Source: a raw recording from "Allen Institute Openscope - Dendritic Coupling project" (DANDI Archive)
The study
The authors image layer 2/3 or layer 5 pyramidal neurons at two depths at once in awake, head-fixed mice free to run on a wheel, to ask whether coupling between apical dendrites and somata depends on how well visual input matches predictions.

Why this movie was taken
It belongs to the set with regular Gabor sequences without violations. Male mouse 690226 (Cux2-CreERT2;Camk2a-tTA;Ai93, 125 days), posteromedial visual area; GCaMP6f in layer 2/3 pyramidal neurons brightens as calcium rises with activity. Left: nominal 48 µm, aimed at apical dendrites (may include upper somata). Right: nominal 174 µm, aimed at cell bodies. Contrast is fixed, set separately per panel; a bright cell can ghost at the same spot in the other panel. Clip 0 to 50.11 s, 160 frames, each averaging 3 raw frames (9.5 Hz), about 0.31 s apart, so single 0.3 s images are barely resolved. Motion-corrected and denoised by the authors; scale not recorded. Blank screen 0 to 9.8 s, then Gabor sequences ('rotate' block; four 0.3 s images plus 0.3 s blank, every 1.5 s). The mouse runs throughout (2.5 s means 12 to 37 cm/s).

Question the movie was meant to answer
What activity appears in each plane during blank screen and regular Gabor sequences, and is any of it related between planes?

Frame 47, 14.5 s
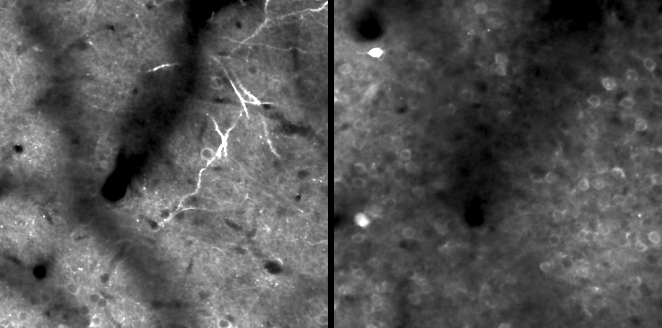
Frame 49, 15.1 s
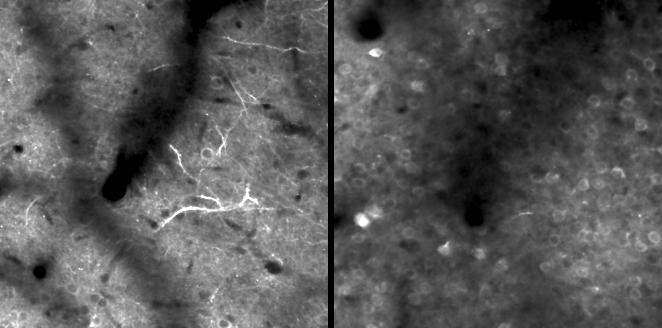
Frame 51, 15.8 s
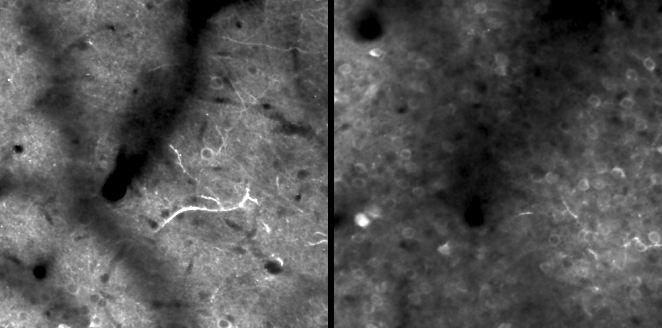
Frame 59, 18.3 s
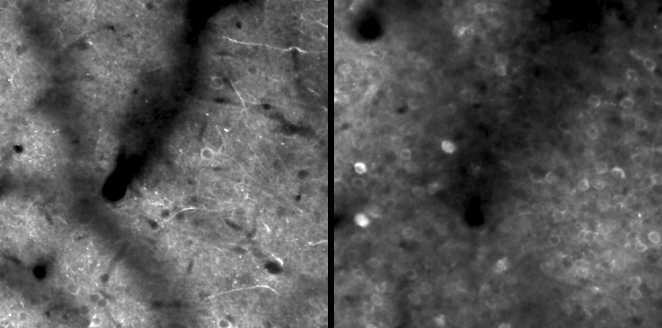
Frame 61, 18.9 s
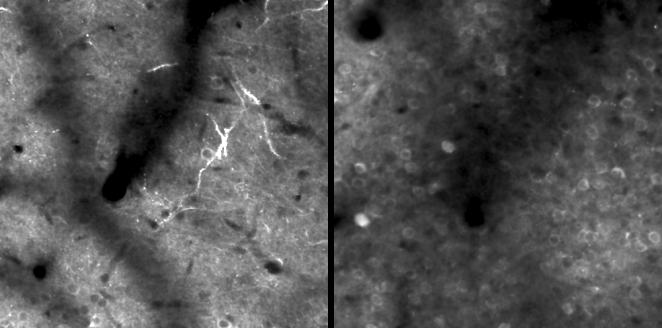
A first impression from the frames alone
A sequence-only neuron responds on successive cycles early, then only rarely. Seen: the soma is silent in the blank, flares at 11.3, 12.9 and 14.5 s, soon after the sequences begin, then only at 21.7, 35.3 and 46.0 s. Each rise starts as a sequence ends. Inference: the notes call this unreliable, but the clustering at the start looks like adaptation or a fading novelty response as the sequence becomes predictable. The late phase could be a response to the last image, to the gap, or a slowly rising signal from an earlier image. Six events in one cell cannot separate decline from chance clustering or a change in behavioural state.

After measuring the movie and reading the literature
A neuron that fires as visual episodes end
One nerve cell in a mouse visual area fires late in, or just after, some repeated picture sequences and brightened after 4 of 4 testable natural-movie endings, while its thinning-out over 40 seconds is weak evidence of adaptation because it was not significant when the same cell was filmed 17 days later.

What cannot be tested comes first: whether repetition itself silences this cell. That needs the full session with each sequence's orientation, pupil and variable gaps, none of which the record supplies. The first reader's adaptation idea is therefore neither shown nor excluded.

What is seen is one neuron in the deep plane of area PM. It is quiet on the blank, then flares in 6 of 26 sequences, cycles 1, 2, 3, 8, 17 and 24. With so few events, the silent blank alone could be chance (0.27). The events come late in the cycle (p 0.004). A decline exists in this clip, at rho -0.40 to -0.54 across windows and still -0.42 without the first three cycles; tests on event timing are mixed, p 0.018-0.157.

The same soma, matched by its surroundings, was filmed 17 days later with the mouse stationary. It again locks late, responding in 12 of 26 cycles, 5, 5 and 2 by thirds. The decline there is not significant, but nor is the difference between days (p 0.14). Active neighbours in the first clip show no strong decline, 0 of 22, only a mild early excess, 60 against 45 responses.

One day after that, with natural movies, the cell brightened after 4 of 4 testable endings, by 0.08, 0.23, 0.08 and 0.83 dF/F, against a maximum of 0.052 in 116 overlapping windows elsewhere. It alone of 39 ROIs did so at all four. Two rises are tiny, and one starts slightly early. I chose this test after seeing the trace.

A pure OFF response does not fit everything: 5 of 6 fitted onsets follow the gap on day 125, but 9 of 11 precede it on day 142. Orientation tuning would predict about a quarter of cycles if the sister dataset's design applies; 23% fits on day 125, 46% on day 142 does not.

Processing matters. Each image averages 0.3 s, about one stimulus, the authors' denoising may blur timing, and the frame-label convention could shift phase by 0.16 s; this can confuse last image with gap but cannot create the flares. Saturation flattens peaks. A 50 s excerpt could make three early events look like a trend.

Gray-period cells are known in V1, the nearest opened paper being PMC10849505. What remains new is one PM cell with late-sequence timing on two days and movie-offset rises. Its cause is untested, and nothing here extends to PM neurons in general.

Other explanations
1. Adaptation or fading novelty: about 25%. For: rho -0.40 to -0.54 on day 125, and still -0.42 without cycles 1-3; non-significant negative trend on day 142. Against: 0 of 22 active ROIs has rho < -0.5, median -0.12; ROIs respond only mildly more in the first nine than last nine cycles (60 v 45 responses; 11 ROIs v 7; day 142: 36 v 31, 6 v 5), which mildly favours this rival; full-size events at cycles 8, 17, 24. Day, block type and running differ between clips, so day 142 is not a clean refutation.
2. Orientation tuning: in the sister dataset mean orientation is redrawn per sequence from four values, so one preferred value predicts about 25% responding cycles. Day 125 gives 6/26 (23%), but day 142 gives 12/26 (46%), which counts against a single preferred value unless tuning or block rule differs. Untested.
3. Running or arousal: 20, 22, 17 cm/s near the first events, up to 37 late; zero on day 142 with the same locking. Not needed for timing; may change gain. Pupil unavailable.
4. Crosstalk or neuropil: ring flat. The left panel at this spot brightens 6-9% in 2 of 6 events and not above its noise (sd 2%) by more than about one sd in the other 4, so the left cannot be the source; the two may be a ghost from right to left.
5. Chance timing: p 0.004 and 0.024 on day 125, repeated on day 142; unlikely.

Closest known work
NEAREST: PMC10849505 (passages opened). Same: L2/3 mouse visual cortex, ABCD sequences with gray gaps, gray-responsive cells, a subpopulation active about 300 ms after gray onset already at baseline, and within-session drift that may be adaptation, bleaching or arousal. Differs: V1, trial averages, no cell tracking across days, no natural-movie offsets in the passages read. Left as new: one PM cell with late-sequence locking on two days 17 days apart plus natural-movie offset rises.
PMC10860604 and PMC10192216 (passages opened): same A-B-C-D-gray design in V1; orientations redrawn, exact images never repeat, said to reduce accommodation; focus on violations.
PMC8397766 (passages opened): V1 grating responses stable across sessions; no offset focus.
PMC8397750 (not opened; abstract): V1 movie episodes stable in time, unstable in gain.

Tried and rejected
Low-threshold ROI detector gave nine onsets and R 0.62 for the target; replaced by a hand-centred soma mask. Shared response cycles between days: not significant. Sub-frame onset fits: rough, residuals to 0.41 dF/F; the wrapped main-movie median printed there is not used. My first claim that the decline 'did not repeat' was narrowed: the between-day difference is p 0.14. Population onset counts fall across the main clip including the blank (65 in the first 2.5 s, 19-23 late) but rise late in another mouse.

